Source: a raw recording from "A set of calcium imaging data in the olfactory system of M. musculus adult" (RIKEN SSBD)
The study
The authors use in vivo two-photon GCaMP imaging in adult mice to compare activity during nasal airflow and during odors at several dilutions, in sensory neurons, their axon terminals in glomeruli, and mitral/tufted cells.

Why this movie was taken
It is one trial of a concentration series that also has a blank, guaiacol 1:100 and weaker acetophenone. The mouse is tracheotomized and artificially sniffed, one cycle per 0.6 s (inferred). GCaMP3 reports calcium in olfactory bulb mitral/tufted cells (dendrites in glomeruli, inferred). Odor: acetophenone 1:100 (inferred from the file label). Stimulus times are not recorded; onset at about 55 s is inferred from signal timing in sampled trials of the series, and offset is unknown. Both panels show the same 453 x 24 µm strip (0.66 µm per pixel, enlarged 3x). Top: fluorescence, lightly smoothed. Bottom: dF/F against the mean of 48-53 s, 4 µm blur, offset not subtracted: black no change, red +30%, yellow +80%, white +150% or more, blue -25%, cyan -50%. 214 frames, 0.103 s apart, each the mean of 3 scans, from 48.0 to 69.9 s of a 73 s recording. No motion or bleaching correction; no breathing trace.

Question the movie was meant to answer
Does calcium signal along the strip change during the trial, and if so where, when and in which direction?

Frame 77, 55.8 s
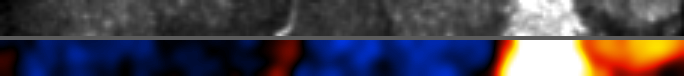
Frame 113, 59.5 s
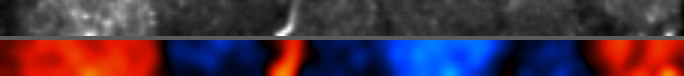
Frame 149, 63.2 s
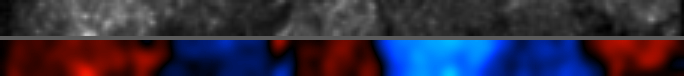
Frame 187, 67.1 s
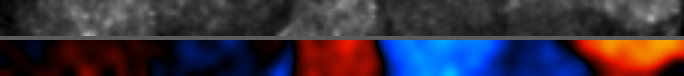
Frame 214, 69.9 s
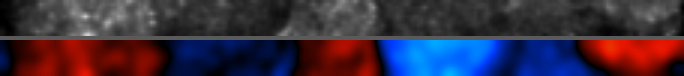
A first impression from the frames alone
Second, late activation with large sniff-locked swings after the inferred odor end, following an initial tonic response. Seen: the core jumps at about 55.3 s with little sniff modulation, fades to its mean by about 61.5 s, then from about 63 s builds deep 0.6 s swings lasting to 69.9 s. The kymograph shows a shift from a near-continuous response to clear sniff-by-sniff bands. The late swings far exceed the baseline cycle. Notes from the series: weaker acetophenone keeps this patch active until about 61.5 s and then drops it below baseline, so the strong odor gives the opposite after-effect. Inference: a high-affinity input may be driven into adaptation or block by strong odor and re-enter its working range as concentration falls, so residual odor is read again sniff by sniff. Released inhibition is the alternative.

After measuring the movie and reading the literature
Strong odor leaves a late, mistimed sniff rhythm
In one trial in one mouse, after a strong smell seemed to end, a single smell-processing unit of the olfactory bulb became active a second time, pulsing with each sniff about 2.7 times more strongly than before the smell and at a different moment of the sniff, whereas after two weaker doses it fell quiet.

What could not be tested comes first: no second 1:100 trial, odor record or input imaging was available, so repeatability and cause remain open.

The far-right glomerulus does broadly what the first reader described, in 1 of 1 trial at acetophenone 1:100. Its mitral/tufted signal jumps at about 55.3 s, sags to its baseline mean by about 62 s, and climbs again to a plateau from about 65 s to the excerpt's end. Late sniff swings are 0.45 against 0.17 before odor, the largest late increase among 24 patch-by-odor-trial combinations. One detail needs narrowing: the rhythm never stops. It persists through the low point and grows. Movement in the plane, repeated frames, frame averaging and display scaling do not explain it; z motion was not measured.

The late activation is absent in 4 of 4 other movies, and in 2 of 2 weaker acetophenone trials the same glomerulus is suppressed afterwards. Those trials reach a similar level with swings above 0.4, so the weak early swings at 1:100 suggest saturation, adaptation or block somewhere before the indicator. That half of the interpretation is supported.

The other half, that fading odor is simply read again, meets a contrary measurement. Weaker-dose responses lead the glomerulus's own airflow rhythm by 72-78°; the late swings lag by 132°, steady within 2°. Through the 1:100 trial the phase moves away from the weak-dose phase, without a jump at the inferred odor end. Patch G2 keeps its phase, so the sniff clock did not slip. Doses below 1:2700 were not tested.

I favor drive that outlasts the odor, expressed as block or inhibition lifts (about 40%). Against this, the late phase still differs by 52° from the strong-odor phase, level and phase are flat where a clearing odor might drift, and other driven structures switch off at about 61.5 s. Circuit rebound (about 30%) is supported by patch G4, raised with a delayed phase after 4 of 4 odor trials but not the blank; yet the core had been excited, not suppressed, for most of the odor. A spontaneous event or altered airflow (about 15%) is possible in one trial; patch G5 rises unprompted in the blank.

Post-odor activity in the bulb is known. The nearest paper opened, PMC13066794, reports persistent OFF activity in mouse glomeruli at fixed concentrations. What may be new is the dose-dependent sign and shifted sniff timing, but the source paper could not be read and may plot this trial. I score it as a new case of a known kind.

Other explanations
1. First reader's: residual odor re-enters the normal working range and is read again as weak odor. About 15%. For: near-maximal response already at 1:2700, so a residue could excite it. Against: late phase about 150° from that at the two weaker doses, and during the 1:100 trial the phase moves away from theirs. In the weaker trials the core's phase goes from about -75° toward 0 as odor ends and swings die. Doses below 1:2700 and 1:300 untested.
2. Post-inhibitory rebound or released inhibition, phase set by sniff-timed inhibition. About 30%. For: rise begins when other driven structures switch off; patch G4 is raised with a delayed phase after odor in 4 of 4 odor trials (+27 to +129°) and not in the blank (+2°). Against: the core was excited, not suppressed, for most of the odor; phase does not jump at offset; the rise takes ~3 s; G4's swing grows only 1.2-1.4-fold, and in guaiacol and 1:100 its phase is already shifted during odor.
3. Altered airflow, z movement or spontaneous state change. About 15%. Against: G2 phase kept, in-plane shift tiny, core flat in blank. For: one trial; blank G5 shows an unprompted rise at ~55-58 s, so spontaneous events occur.
Projection, averaging, excerpting: single plane, no projection. Three-scan averaging damps 0.6 s swings equally in all windows and trials; alternate frames agree. The 48-53 s baseline and the display offset scale amplitude, not phase. The excerpt hides the end, not the rise.

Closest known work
Nearest: PMC13066794 (opened passages): mouse bulb glomeruli and locust neurons, acetophenone among the odors. Same: odor-specific OFF activity for many seconds, rebound after suppression, suppression of active glomeruli. Differs: fixed concentrations (it lists concentration dependence as untested); OFF anticorrelated with ON, whereas this glomerulus is active in both at 1:100 and suppressed after weaker doses. Left as possibly new: dose-dependent sign of the after-effect and shifted sniff phase, from one trial.
PMC3578271 (opened passages): OFF responses in juxtaglomerular neurons; transient, in interneurons.
PMC6397952 (opened passages): mitral/tufted cells signalling concentration decrements from sniff to sniff; spikes and concentration steps.
PMC8059884 (opened passages): glutamate input to mitral/tufted dendrites that can return slowly after offset; no gap and second rise in the passages read.
PMC5890244 (opened passages): outputs of one glomerulus, acetophenone a ligand; first sniff only.
PMC11908152 (opened; offset/rebound terms gave no match): non-monotonic concentration responses.
PMC3761593 (Patterson 2013, odor afterimage) and PMC3098702 (Ghatpande and Reisert 2011) are not in the open collection: leads only.

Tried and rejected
Indicator/display ceiling as cause of weak early swings: unlikely. Gamma or color scaling: phase unchanged. In-plane drift, spliced frames, different structure: rejected. Clock slip: rejected by G2 and blank. Frame aliasing and choice of sub-region: rejected by alternate-frame and 8-sub-region fits. T = 0.600 s left slow phase drift; T = 0.6008 s, set from the blank, removed it. A clean silence between two activations: rejected, since the rhythm persists through the low point. Fetching another dilution failed.

